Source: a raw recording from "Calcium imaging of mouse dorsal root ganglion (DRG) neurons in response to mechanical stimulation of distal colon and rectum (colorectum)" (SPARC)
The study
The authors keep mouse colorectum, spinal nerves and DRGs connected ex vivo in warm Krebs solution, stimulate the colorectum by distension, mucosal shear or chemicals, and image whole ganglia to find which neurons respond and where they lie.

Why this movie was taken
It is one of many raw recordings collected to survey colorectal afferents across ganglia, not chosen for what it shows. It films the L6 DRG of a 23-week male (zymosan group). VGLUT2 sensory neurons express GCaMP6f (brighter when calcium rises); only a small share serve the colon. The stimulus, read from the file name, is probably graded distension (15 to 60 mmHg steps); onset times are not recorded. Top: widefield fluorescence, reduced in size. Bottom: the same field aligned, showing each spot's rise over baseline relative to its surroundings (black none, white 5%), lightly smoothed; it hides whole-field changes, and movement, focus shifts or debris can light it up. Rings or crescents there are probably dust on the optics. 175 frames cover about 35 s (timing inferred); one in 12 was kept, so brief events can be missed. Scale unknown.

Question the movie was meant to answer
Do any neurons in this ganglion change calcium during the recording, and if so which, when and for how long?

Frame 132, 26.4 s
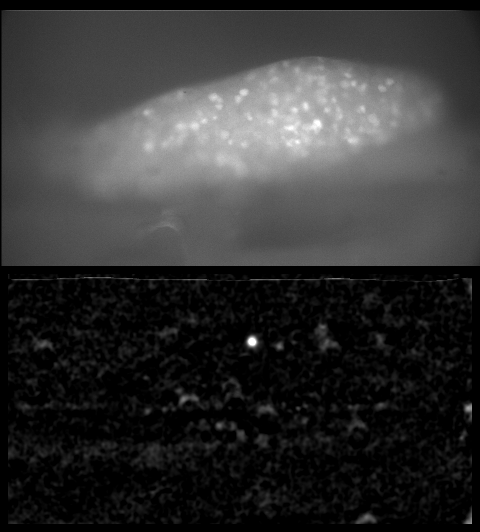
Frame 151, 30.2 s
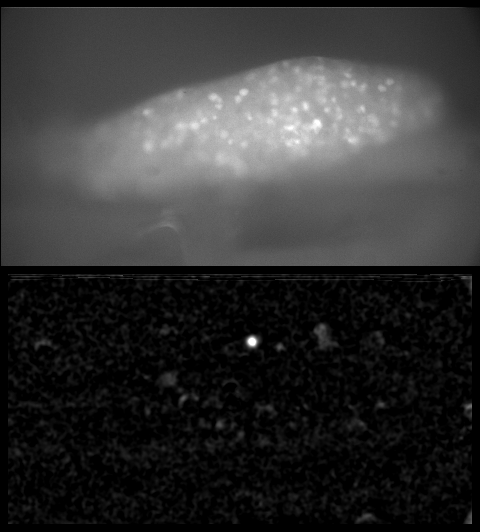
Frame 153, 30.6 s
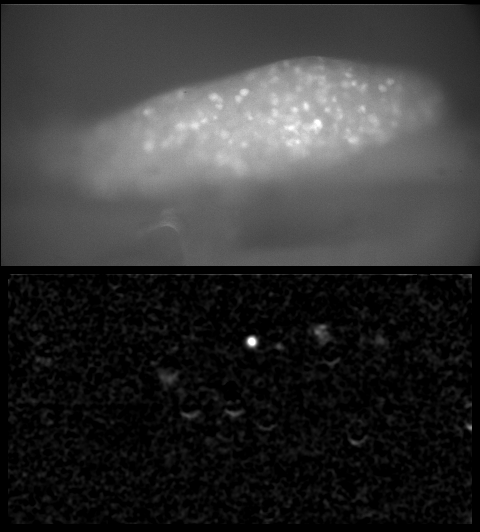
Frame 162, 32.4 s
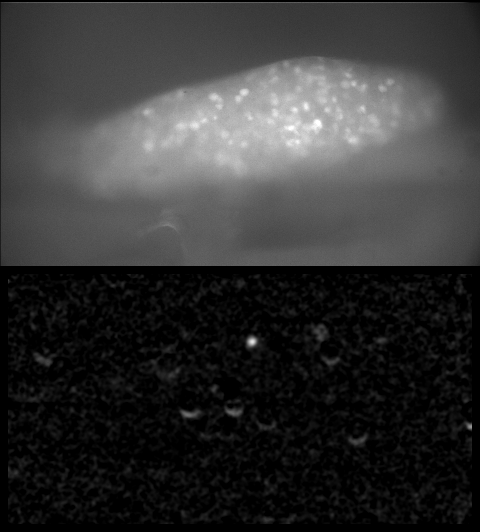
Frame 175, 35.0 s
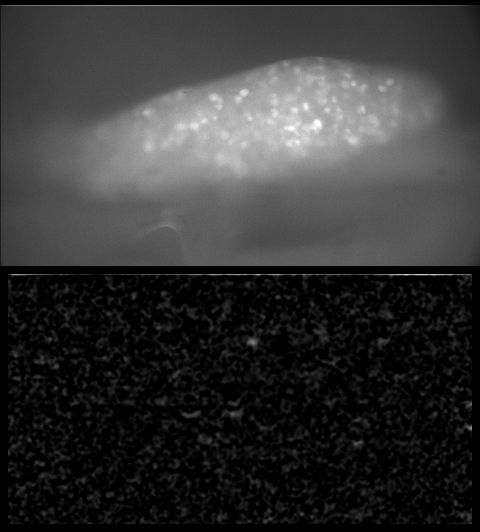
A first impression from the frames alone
After-discharge with a fresh calcium rebound more than 3 s after the last release. Seen: after the ganglion slips back at 30.0 to 30.6 s, this soma falls slowly, reaches about 3.6% near 33.0 s, climbs to about 5.5% by 33.6 s and is still about 3% at 35.0 s. No new displacement accompanies the climb. Established: passive clearance should fall steadily, so a rebound needs new calcium entry. Inference: spikes probably restart from a post-distension contraction, lingering chemical or inflammatory drive (the mouse is in the zymosan group), or firing generated in the axon or soma. After the third release the same cell halved in just over a second, so slow clearance is not a fixed property of the cell.

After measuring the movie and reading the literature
One late calcium flash after colon distension ends
In a mouse ganglion still wired to the colon, one stretch-sensing nerve cell gave a single small calcium flash about three seconds after the strongest stretch ended, no larger than the weak flashes it gave earlier, so the flash need not be caused by the stretch ending.

The rebound is real, but it was seen after 1 of 12 releases, in one cell. Whether release caused it could not be tested: there is no pressure trace, voltage, nerve block or usable saline comparison.

The neuron lies on the upper border of an L6 ganglion. Displacement marks four steps of about 5 s, matching the 15 to 60 mmHg protocol. The cell gives a small transient early in steps 1 and 2, about 4% in step 3 and 8% in step 4.

After the fourth release its signal falls to 3.1% at 33.0 s, climbs to 4.6% by 33.6 s and declines to 2.2%. None of 304 control spots or 92 static somata rebounds half as much, the result holds for every core and ring size tried, and sharpness does not track it. It is present in the unsmoothed upper panel. The first reader's statement that nothing moved needs correcting: the ganglion crept about 1.7 px in the distension direction between frames 162 and 168.

A rise needs fresh calcium, and spikes are the likeliest source. 'After-discharge' goes further. The event is about 1.6%, no larger than transients the cell gave in steps 1 and 2 and, importantly, at frame 2 before any displacement. One pre-stimulus event in about 86 frames predicts such an event in the final window with probability 0.23, but the range is 0.01 to 0.76. Background firing is therefore a live rival.

The slow decay is suggestive. The signal took 2.2-2.4 s to halve, against 1.0 s after release 3 and in the repeat recording. At matched levels the constants are 12.1 frames against 8.7 or 6.1 after release 3, depending on the last frame used, and 4.7 in the repeat. Falling-rate firing and slower clearance of a larger load both fit, and the deconvolution cannot separate them.

Repeats did not support it. In the second run the cell responded to step 1, fell silent during step 2 and showed no rebound; in the noisier second-layer run none was clear. The post-release creep recurred without a response. Four other responsive spots in this movie do not rebound at that moment.

The source paper scores whether cells respond and, in the parts read, does not discuss firing after release. The nearest opened paper, PMC6513768, gives a 1-2 s return to baseline for somatic transients. What is left as new is one late transient in one cell. The contraction, axonal and zymosan explanations are untested. It is probably ordinary residual or background firing.

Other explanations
1. Background spike unrelated to release (about 0.35). For: frame 2 event; chance about 0.23, poorly bounded; 1 of 12 releases. Against: no such event in the pre-stimulus frames of the two repeat movies.
2. Small bowel movement or pressure change as trigger (about 0.25; also a form of spiking). For: ganglion creeps back about 1.7 px in the distension direction over frames 162-168. Against: same creep in the repeat with no response, though the cell was by then unresponsive; four other responsive spots do not rebound at frame 168 (-0.46 to -0.12). One of them (x381, y75) brightens later, frames 170-173, in a map also lit by dust.
3. Slow clearance or store release after a large load (rebound 0.1; slow decay 0.45). For: largest response, 8%; decay slower with load. Against: repeat recording fell with a 4.7-frame constant after a 6% plateau; clearance alone cannot make a rise.
4. Motion, focus, dust or display (under 0.03). Against: controls, sharpness, ring sizes, no dust ring seen at the spot.

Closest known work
Nearest: PMC6513768 (opened, passages). Same lab, same kind of preparation, intact L6 DRG, 5-s steps; transients validated as spikes, return in 1-2 s. Differs: no match for after-discharge, spontaneous, ongoing, release or cessation. Left as new: one late transient in one cell after one release.
PMC7991386 (opened, passages): same method; single-spike transients last 1.31 s. No post-release analysis found.
PMC3791392 (opened, passages): stretch-activated calcium in rectal afferent endings with gut paralysed; endings and not somata.
PMC6288476 (opened, passages): review; muscular afferents respond to contraction too, which would allow rival 2.
PMC4220011 (opened, passages): colonic nerve firing with baseline discharge and repeated distension; no after-discharge passage found.
PMC7811974 (not opened, abstract opening only): spontaneous activity in L6/S1 neurons in rat colitis; not tied to release.
That visceral afferents show after-discharge and background firing is established knowledge, not tested by these searches.

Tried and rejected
Misregistration: panel already aligned within 0.35 px; rebound present before and after my registration. Template tracking of dust was unstable; I used the black border with sub-row correction, good to about 1 px. Motion blur as the cause of the fast fall after release 3: contrast of 78 static somata drops only 1% at frame 126, the soma 9%, so the fall is mostly real. A looser 'local rise' measure reached 1.0% after the last release of the repeat, with a rebound statistic of only 0.25, so it was too noisy to use. Rebound values of 1.25 (2d, frames 53-60) and 1.20 (Lyr2_2d, frames 57-63) appear at window edges, from the plateau end and an event at frame 55, before release; I did not count them. Saline control: unusable. Also seen: in the second run the cell fires from step 1, falls silent in step 2 and stays silent, so its threshold class is not stable.

